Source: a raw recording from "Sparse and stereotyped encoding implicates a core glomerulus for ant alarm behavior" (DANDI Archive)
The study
The authors image odour-evoked calcium signals in the antennal lobe, the brain's first smell centre, of living clonal raider ants (Ooceraea biroi). They ask how alarm pheromones are represented across glomeruli and how alike this is between individuals. General odorants and a paraffin oil control were also tested.

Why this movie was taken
It is one of many recordings, from the general odorant set; nobody chose it for what it shows, and it may be uneventful. A 60-day-old worker expresses GCaMP6s in olfactory sensory neurons (ObirOrco-QF2, 15xQUAS-GCaMP6s; also ie1-DsRed). Axons in a glomerulus brighten as calcium rises. Propionic acid (48%) is given from 2.3 to 7.3 s. Right antennal lobe; up is lateral, right is anterior, though the picture may be rotated or mirrored. Left panel: fluorescence, dim planes brightened. Right panel: largest dF/F among planes against the first two volumes, black 0% or less, white +183%; falls are not shown, and movement or depth drift can cause speckle, patches or bright edges. Maximum projection of 8 of 33 planes (35-140 µm deep, 15 µm apart), so depth is lost. Sideways movement was corrected; bleaching was not. 40 volumes, about 1.2 s apart, 0 to 47.18 s; 0.385 µm per pixel.

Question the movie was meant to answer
Does calcium in the sensory axons change around the propionic acid stimulus, and if so where, when and for how long?

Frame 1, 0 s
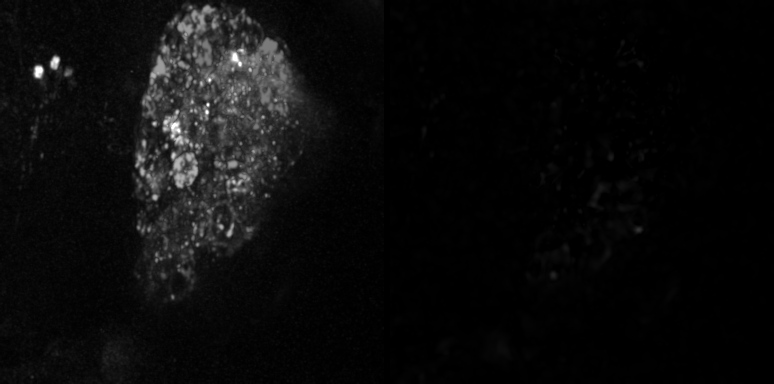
The antennal lobe is at rest, about two seconds before the odour arrives. Olfactory sensory neurons in the antenna send axons here. In insects generally, neurons sharing a receptor converge on the same glomerulus, and ants have several hundred glomeruli. When an odorant opens the receptor-Orco channels, spikes travel down these axons, calcium enters their terminals, and transmitter is released onto projection neurons and local interneurons. GCaMP6s reports that calcium in the sensory axons only; the second-order cells are unlabelled.

Resting indicator already outlines the lobe as a crowded mosaic of axon-filled patches, including a distinct rounded glomerulus in its middle portion. Resting brightness varies, which may reflect differences in expression, axon density or baseline calcium, so a bright patch is not necessarily an active one. The intense spots outside the lobe are unidentified.

The dF/F map is almost black, with only faint, scattered flecks. This volume helps define the baseline, so near-zero change is built in and cannot exclude ongoing spontaneous firing.

Propionic acid will test which Orco-expressing neurons respond. In other insects, many acids act mainly through ionotropic receptors that do not need Orco, so a sparse response, or none, is plausible, although the high dose could recruit more neurons.

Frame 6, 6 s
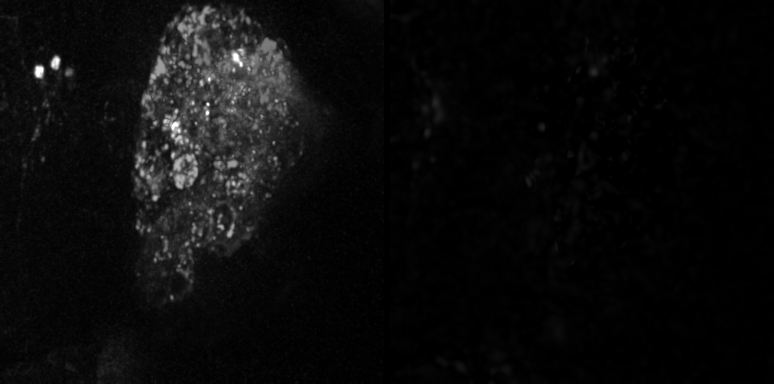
The sensory axons show no clear calcium response, although propionic acid has now been on for about 3.7 s. The rounded glomerulus and its bright neighbours keep their resting brightness, and the faint dF/F flecks inside the lobe change place from volume to volume without outlining a glomerulus, much as they did before the odour.

A thin strand outside the lobe, near the unidentified bright spots, looks slightly brighter in the last two volumes. It lies outside the glomeruli, and a small depth shift could explain it, so I would not call it an odour response.

This early silence says little about whether labelled neurons will respond. A related study of the same GCaMP6s line used the first five volumes as baseline because responses were usually not yet detectable, and it did find a propionic acid response in an Orco-labelled glomerulus (PMC11265976). Slow odour arrival is therefore a likely reason. Acid detection through Orco-independent receptors, whose neurons are probably unlabelled here, a response in planes not shown, or one too weak for this scale remain possible.

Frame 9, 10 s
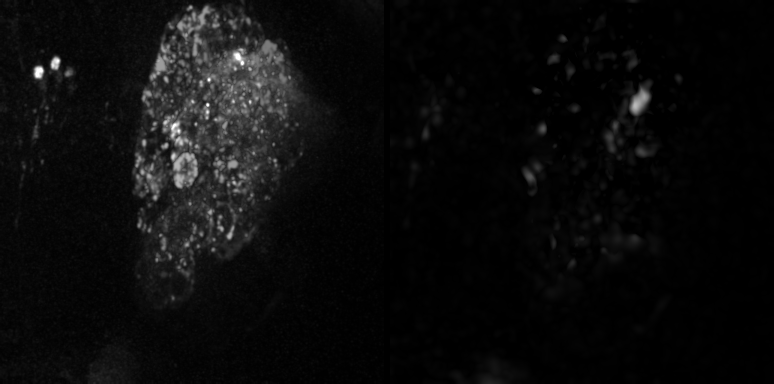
A localised calcium rise is developing in the sensory axons on the anterior-lateral side of the lobe. One compact patch, somewhat smaller than the rounded glomerulus, appears at about 7 s and strengthens in the next two volumes, past the end of the odour at 7.3 s: its mean signal goes from about 10% to 35% to nearly 60% above baseline. Its fixed place and steady growth fit one glomerulus filling with calcium, with weaker patches joining just medial to it. Some Orco-expressing neurons therefore probably do respond, while the rounded glomerulus shows no clear rise.

The start, nearly 5 s after the odour was switched on, suggests slow odour arrival or a slowly building response. Tissue movement is the rival: the unidentified spots outside the lobe brighten at 7 s and then fade, and streaks appear along the lobe's posterior margin. But the lobe's anatomy stays close to its pre-odour state while the patch keeps growing, and the patch outlasts the outside spots, so movement explains it poorly. Its decay should help decide.

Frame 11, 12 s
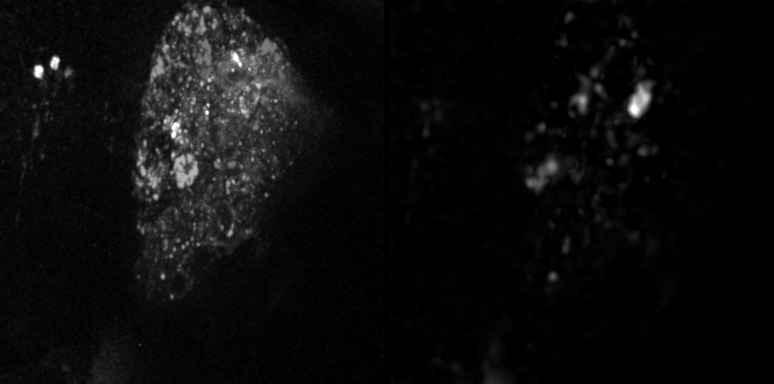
Calcium is still climbing in the sensory axons of the anterior-lateral patch, from just under 60% above baseline at 10 s to about 90% at 12 s, nearly 5 s after the odour ended. Its outline stays steady, as expected of one glomerulus, and a rim around it begins to show in resting-level fluorescence, first along its medial edge at 11 s and then as most of a ring. If spiking had stopped with the odour, GCaMP6s should soon begin to fade, so acid lingering around the antenna or prolonged firing probably drives the continued rise.

The tissue does shift between 11 and 12 s. The rounded glomerulus takes on a more notched, lobed outline, the lobe's medial end looks different, and a grey patch laterally becomes clearer. Most of the candidate's growth came before this shift, so displacement cannot be its main cause. The new patch posterior to it, absent at 11 s, and the changing one by the posterior margin appear or strengthen together with the shift, so I would not count them as recruited glomeruli. The first patch remains the only candidate response.

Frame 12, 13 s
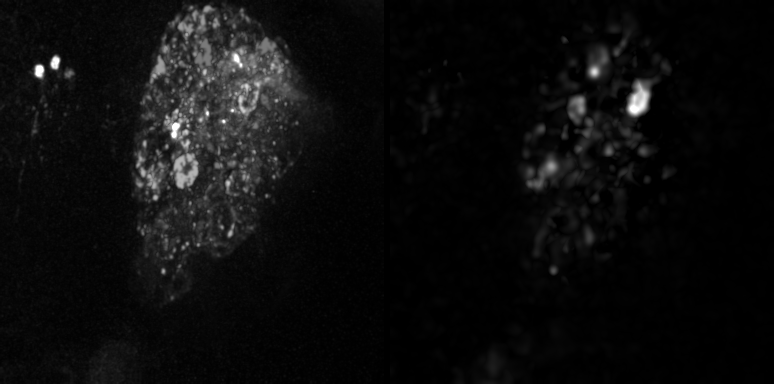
The sensory axons of the anterior-lateral candidate now stand out as a glomerulus-like ring in resting-level fluorescence as well as in dF/F, nearly 6 s after the odour ended. The ring has a bright rim and a dimmer core, which would fit sensory terminals concentrated around a glomerulus's edge, as described in many insects. It has taken shape over successive volumes, from a medial rim at 11 s to most of a ring at 12 s and a sharp one now, while dF/F rose to about 110% above baseline. Calcium filling those terminals is the simplest reason, although the depth shift probably adds to its sharpness at 13 s.

Tissue movement clearly continues: fine flecks spread through much of the lobe, and its medial margin changes shape again. The weaker patch posterior to the candidate persists but changes from a hooked streak to a compact oval, so it could be a second glomerulus or tissue entering the plane. A lateral spot, faint a volume earlier, flares in this one. The candidate still shows no decay; its rise is slowing, which may mean its calcium is nearing a plateau.

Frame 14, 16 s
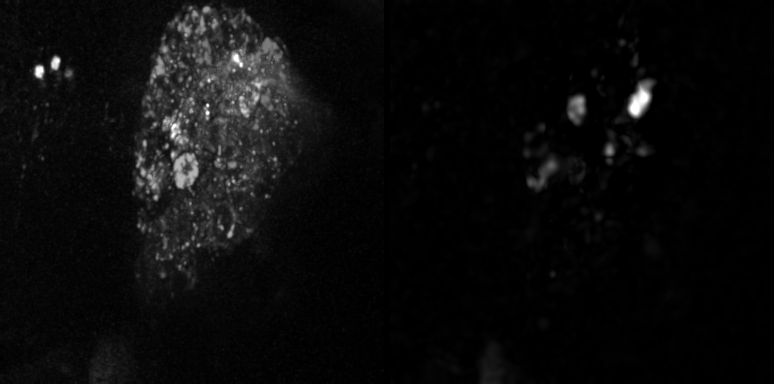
The sensory axons of the anterior-lateral candidate hold raised calcium as the tissue settles. By 16 s the fine flecks across the lobe have mostly cleared and the lateral spot is gone, so much of the lobe again resembles its pre-odour state, as expected if the brain has moved back towards its starting depth. The candidate nevertheless stays at about 110% above baseline nearly 9 s after the odour ended. Its ring is blurred and notched in resting-level fluorescence but still traceable, so its sharpness at 13 s was partly a depth effect, while the signal itself is not.

The compact oval posterior to it also persists, at a little over half the candidate's strength. It may be a second, weaker glomerulus. But it came into view with the shift, after the odour had ended, and a small residual displacement could keep it there.

Weaker patches near the posterior margin and medial to the candidate also remain, but their identity is less certain. Lingering acid or prolonged firing is the better explanation for the candidate's persistence.

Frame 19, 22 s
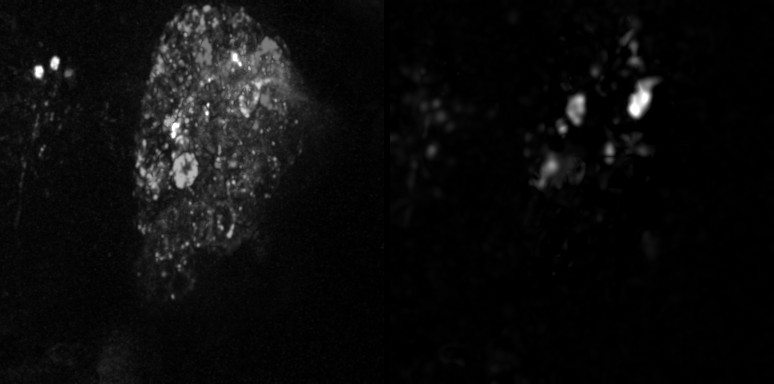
The sensory axons in the two main patches hold their raised signal almost unchanged, nearly 15 s after the odour ended. Neither the anterior-lateral candidate nor the compact oval posterior to it shows clear decay or a moved outline. GCaMP6s usually fades within seconds once firing stops, so real calcium signals would need continued drive, probably from acid lingering at the antenna or from neurons that keep firing. A lasting local displacement would also give a plateau.

The weaker patches behave differently. The one near the posterior margin fades by 19 s and returns by 22 s with a changing shape, while a small spot beside the oval strengthens steadily. The rounded glomerulus shows only a thin, flickering rim, which suggests edge motion rather than filling. The strand and spots outside the lobe, on its posterior side, reappear from 19 s, so the tissue had not fully settled at 16 s. The two main patches ride through this renewed shift, which modestly favours calcium there, more securely in the candidate, which was already rising before the tissue first moved.

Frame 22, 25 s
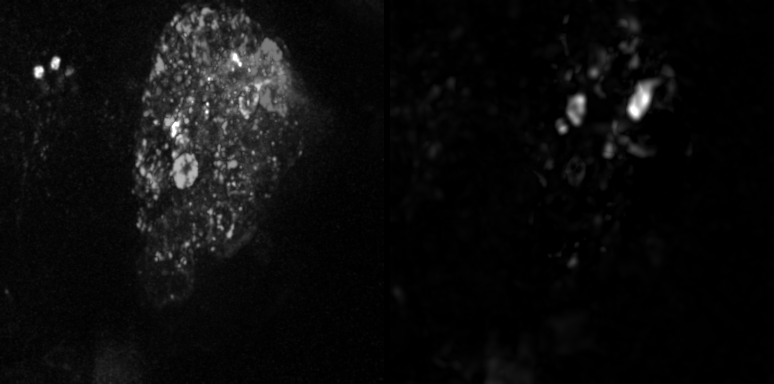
The sensory axons in the two main patches keep their raised signal nearly 18 s after the odour ended. The anterior-lateral candidate may dim marginally, but no more than its flicker between volumes, and the oval posterior to it is essentially unchanged. If this is calcium, entry must still be nearly balancing removal, so the neurons are probably still firing, through lingering acid or slow recovery. A fixed displacement could still mimic this plateau.

Around them the tissue is still shifting. The patch by the posterior margin fades strongly by 24 s while the rounded glomerulus shows a faint, lobed ring matching its own anatomy, too weak to separate calcium from slight depth drift. A lateral spot flares at 23 s and then weakens, and the lobe's anterior-medial margin changes shape.

The small spot beside the oval, which had been strengthening, is now present in every volume. It sits near axons that are bright at rest, so a small shift could produce it.

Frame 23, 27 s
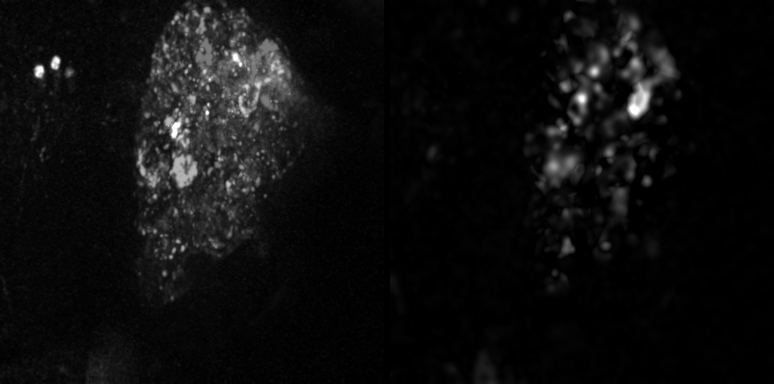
The brain has probably lurched in depth again, nearly 20 s after the odour ended, rather than many sensory neurons firing together. Patches and flecks spring up across much of the lobe in under two seconds, while its anatomy changes with them: the rounded glomerulus becomes notched, a grey patch appears laterally and the medial margin alters, much as at 12 s. That repeat suggests the tissue returned to a similar displaced position, perhaps through body-muscle or gut movement. The new diffuse patch near the posterior margin arises with this shift, so it is weak evidence for another active glomerulus.

The anterior-lateral candidate stays strong in the same place, although its outline shortens and its core dims. Persisting in both displaced and more settled tissue favours raised calcium in its axons, with continued firing the likely cause. The oval posterior to it thins to an uneven rim with one bright end, so its signal depends more on depth and its status as a second responder is less secure.

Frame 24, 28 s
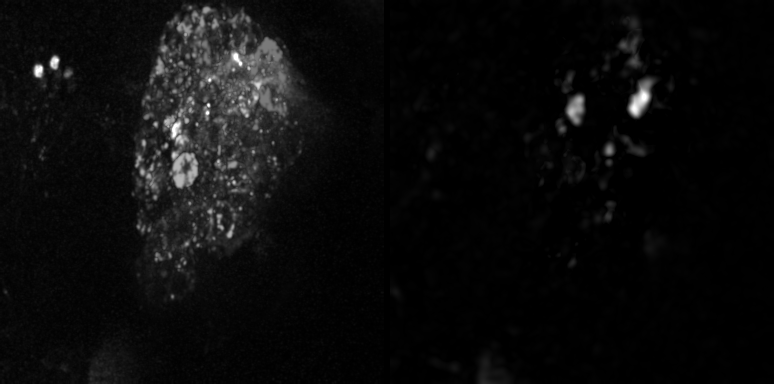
The brain has sprung back towards its resting depth within one volume, and the anterior-lateral candidate's axons may be starting to lose calcium, about 21 s after the odour ended. Their mean signal is about 93% above baseline, against 105% or more throughout the earlier settled volumes and 108% just before. The fall is small and the tissue has just moved, but a similar resting anatomy with less signal is what the first stage of clearance would look like.

The rounded glomerulus regains its smooth outline, while the scattered flecks and the diffuse patch near the posterior margin almost vanish. Such a widespread loss in about 1.2 s, together with the anatomical change, fits tissue returning to position better than calcium being cleared from many axons at once.

The oval posterior to the candidate fills in again as a compact, glomerulus-sized patch, so its thinning at 27 s was probably a depth effect. Because it first appeared with a tissue shift, a residual displacement remains possible there. Small spots and a streak medial to the two patches remain weak and uncertain.

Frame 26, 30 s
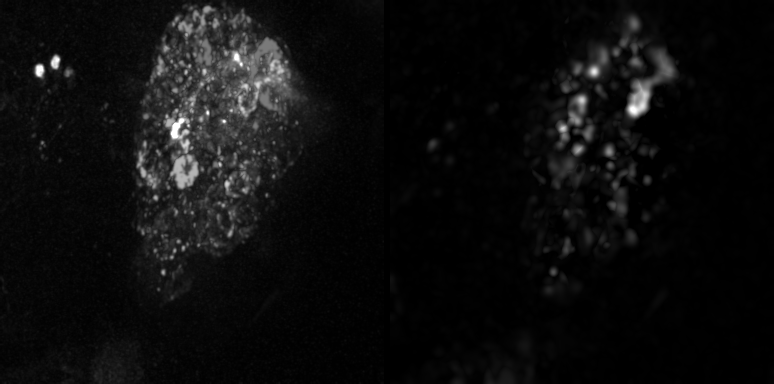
The brain has probably lurched in depth a third time, about 23 s after the odour ended. At 29 s the lobe still resembled its settled state, with both main patches holding and only a small spot beside the oval gaining. Within the next volume, blobs and flecks spread across most of the lobe, while the rounded glomerulus becomes notched and a grey patch enters laterally, as at 12 and 27 s. Such recurring displacement fits body or gut movement better than many sensory neurons firing together, so the new spots are poor evidence of recruitment.

The axons of the anterior-lateral candidate keep a strong signal, now with a hollow centre, and its ring reappears in resting-level fluorescence, as at 13 s. The ring's return with the shift suggests a real glomerulus whose rim is best seen at this depth. The faint arm extending laterally from it is probably displaced tissue. The oval again thins and dims, so its signal remains depth-sensitive. Sustained calcium is still likely in the candidate, but its size cannot be judged from this volume.

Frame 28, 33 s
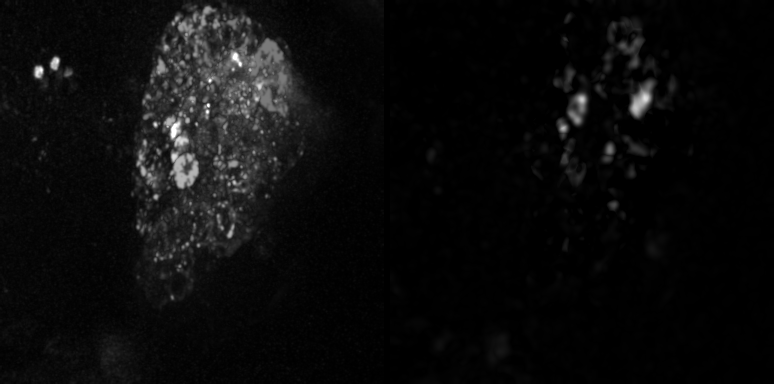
The anterior-lateral candidate's axons are slowly losing calcium, now nearly 26 s after the odour ended, as the brain returns close to its resting depth. The displacement lasted through 31 s, then reversed within about a volume: the rounded glomerulus regains its rounder outline, the extra lateral grey patch leaves, and most scattered blobs fade with the arm beside the candidate. This supports reading that arm and those blobs as displaced tissue rather than recruited axons.

The candidate's ring almost disappears from resting-level fluorescence, and its dF/F is about 78% above baseline. The step down from the displaced volumes is partly depth. But the settled volumes alone fell from about 110% at 22 s to 93% at 28 s, and the displaced ones from 108% at 27 s to 94% at 31 s, so the decline does not depend on position and probably means that drive from the odour is fading.

The oval holds at about 60%, with its core still darker than its ends. A small residual shift is still possible, as the faint rim at the rounded glomerulus suggests incomplete realignment.

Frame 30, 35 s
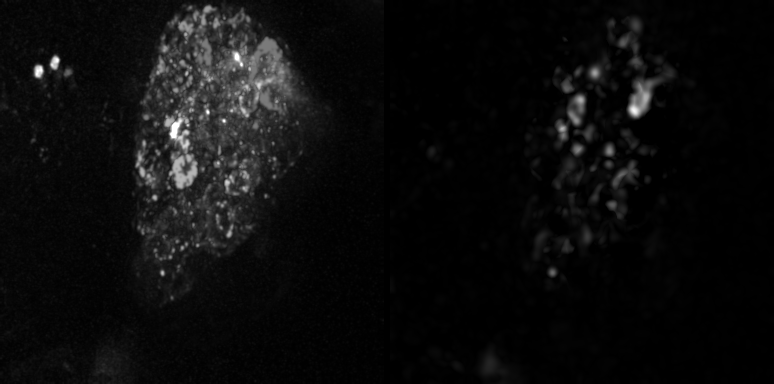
The brain has probably shifted in depth a fourth time, about 28 s after the odour ended. At 34 s most of the lobe still looked settled, and both main patches held their signal. By 35 s weak blobs and curved streaks have spread through the lobe, the rounded glomerulus is notched, and the lateral grey patch is back with a spot beside it. One curved streak in the medial half coincides with a ring that has just appeared in resting-level fluorescence, so it more likely marks another glomerulus entering the imaged planes than its axons starting to respond.

The anterior-lateral candidate's ring and lateral arm return together, supporting their dependence on depth. Its signal does not recover with them: at about 75% above baseline it is well below the 94% it showed at 31 s, when the tissue was displaced in a similar way. That favours calcium slowly leaving these axons. The oval, which filled in at 34 s, hollows and dims again. Each patch's shape therefore follows tissue position, but the candidate's slow fading does not.

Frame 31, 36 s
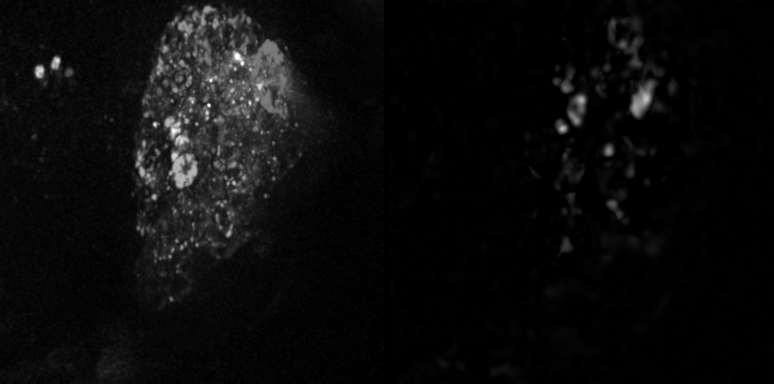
The brain has largely returned from its fourth depth shift, about 29 s after the odour ended, and the sensory axons in the two main patches still carry raised but lower signal. The rounded glomerulus is less deeply notched, the extra lateral grey patch has gone, and most blobs and curved streaks have faded within about 1.2 s. So broad a loss, together with the change in anatomy, fits tissue moving back better than calcium being cleared from many axons at once.

The anterior-lateral candidate loses its lateral arm and bright end and becomes more evenly filled, at about 67% above baseline. Part of this step follows the realignment, but it is also below the 78% seen at 33 s after the last realignment, so slow calcium clearance continues. The oval keeps a dark core, and a faint outline near the lobe's lateral margin suggests realignment is incomplete.

Two small spots, one beside the oval and one medial to the candidate, stay compact while their surroundings clear. They could be small active axon clusters, but a residual shift of bright terminals is equally plausible.

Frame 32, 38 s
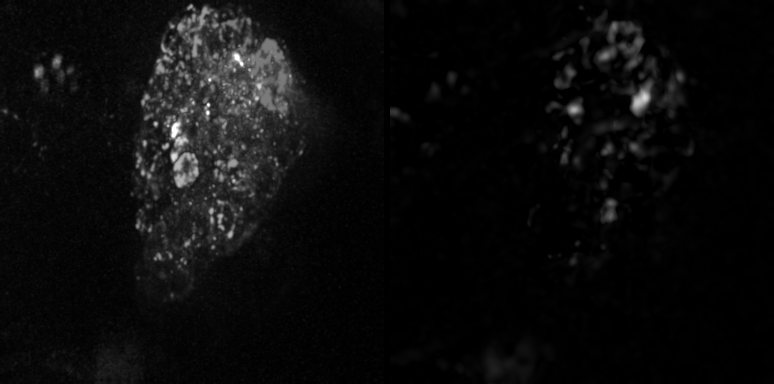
The brain has probably lurched in depth again, about 30 s after the odour ended, this time to a different position. The unidentified spots outside the lobe dim and break into several fainter ones, the rounded glomerulus becomes smaller and more hollow, and the medial end is rearranged. Blobs and streaks spread through the lobe in the same volume. The faint outline at the lateral margin sharpens into a ring, more likely a glomerulus entering the imaged planes than its axons starting to fire.

The axons of the anterior-lateral candidate keep a strong, compact signal in the same place, so sustained calcium still fits, although displacement may add to it. The oval shrinks to a single blob without its dark core, showing again how far its form depends on depth.

The small spot beside the oval disappears and the one medial to the candidate dims and breaks up. That weakens my suggestion of small active axon clusters, though displacement could also hide them.

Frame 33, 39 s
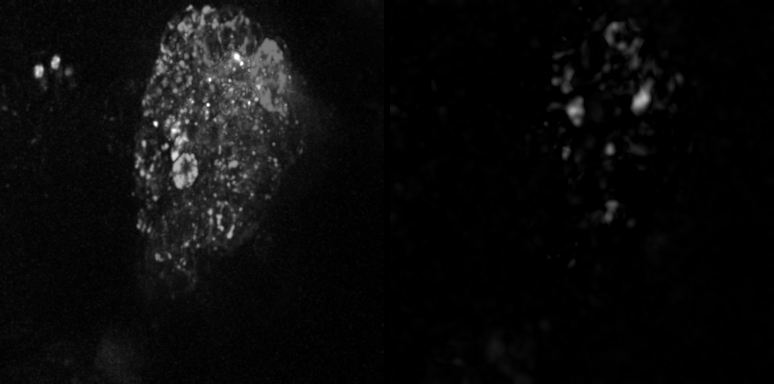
The brain is moving back from its latest lurch, though not all the way, and the anterior-lateral candidate's axons have dropped to about half their peak signal, some 31 s after the odour ended. The candidate keeps its place and outline but falls from about 71% to 55% above baseline in this volume. Realignment may account for part of the step. It is nevertheless lower than after any earlier realignment, which fits calcium being cleared as the neurons' drive wanes.

The spots outside the lobe re-form as compact points and the rounded glomerulus regains its size but stays notched. Many of the blobs and streaks fade in the same volume, and the lateral-margin ring dims to a partial outline, so it was more likely displaced tissue than newly firing axons.

The oval fills out again to about 55%. It now matches the candidate in mean signal, mainly because the candidate has faded while the oval has changed less.

The small spot medial to the candidate is compact again, so its break-up at 38 s was probably displacement; axon activity there remains unproven.

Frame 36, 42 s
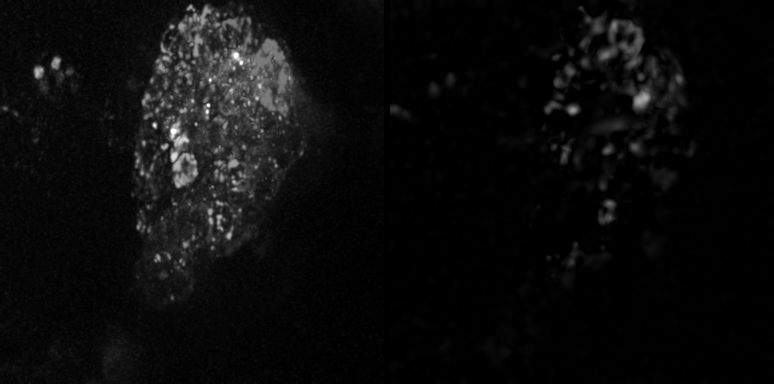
The brain has probably shifted in depth once more, about 34 s after the odour ended, and this time it stays displaced for at least two volumes. The spots outside the lobe flare at 40 s, then by 41 s the medial end is rearranged, and a diffuse patch appears at the anterior-medial margin. These changes involve unrelated tissue at once, so they fit movement better than new odour-driven firing.

The anterior-lateral candidate's axons stay in the same place at a little over 50% above baseline, less than half their peak, losing only a narrow lateral extension. Their calcium is therefore lower than before but not yet back to rest. The oval instead shrinks within about 1.2 s to a small spot beside a separate hooked piece, and its mean signal halves. Since this coincides with the shift, calcium clearance need not be involved, and it shows again that the oval is much more sensitive to depth than the candidate.

The lateral-margin ring strengthens again from 40 s and persists. Its hollow form suggests a glomerulus, but its link to repeated shifts still favours displacement over recruitment.

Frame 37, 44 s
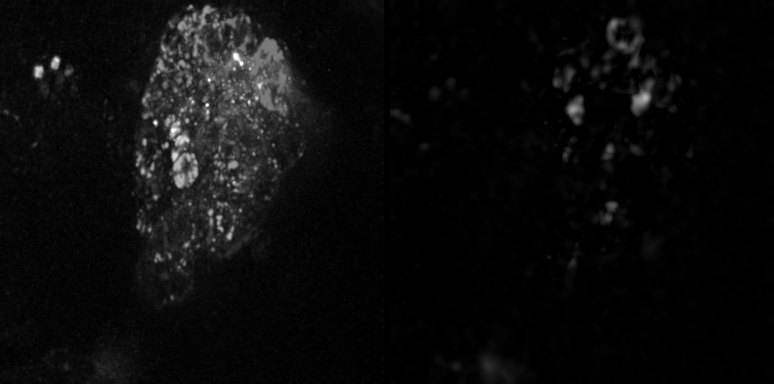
The brain is moving back towards its resting depth, and the sensory axons in both main patches still carry raised signal more than 36 s after the odour ended. The diffuse patch at the anterior-medial margin almost vanishes and many flecks thin out in about 1.2 s, as expected when tissue realigns. In the same volume the oval refills from a small spot into a compact, glomerulus-sized patch. This recovery shows that its shrinkage at 42 s was mostly displacement, not calcium leaving its axons.

The anterior-lateral candidate regains its narrow lateral extension and holds at a little over 50% above baseline, through a shift that doubles the oval. Its lower level than at 22 s is therefore not just this latest displacement, and is better read as calcium partly cleared.

The lateral-margin ring weakens as its surroundings clear but remains distinct. Its dimming ties it partly to the shift; slow depth drift or late calcium entry could explain why it persists, and its late onset makes drift likelier. A diffuse glow medial to the lobe lies outside the glomeruli and is probably movement.

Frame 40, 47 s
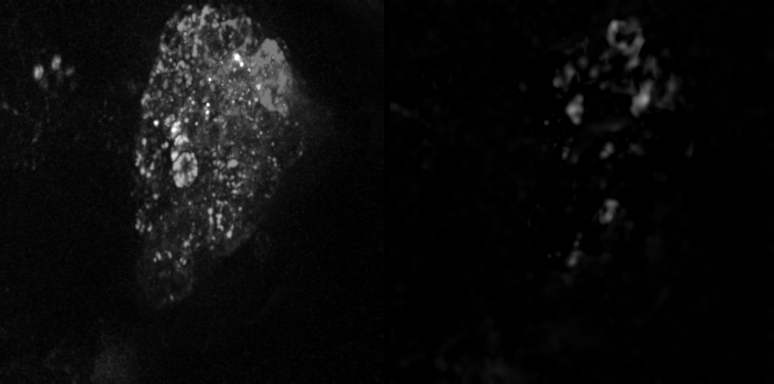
The recording ends with the anterior-lateral candidate's axons still above baseline but largely recovered, nearly 40 s after the odour ended. Their mean signal slips to about 43% above baseline by 47 s, just over a third of its peak near 19 s. The oval is at about 40%. The glow medial to the lobe fades by 46 s, supporting movement as its cause.

The lateral-margin ring stays steady among blobs that vary between volumes. In the medial half, two fragments join into a compact patch at 45 s and hold. It overlies axons bright at rest, so slow depth drift is likelier than such late recruitment.

The candidate is therefore a probable glomerular response: it began around 7 s, rose smoothly for about 10 s, held near its peak until about 27 s and then faded. Lobe-wide loss of fluorescence, roughly a tenth, is too small to explain that fading, and depth drift alone would not be expected to give so smooth a course through repeated lurches. A repeat propionic acid trial in this ant, with different movements, shows a patch at the same site with a similar rise and fall. A paraffin oil control is still needed to tie it to the acid itself.

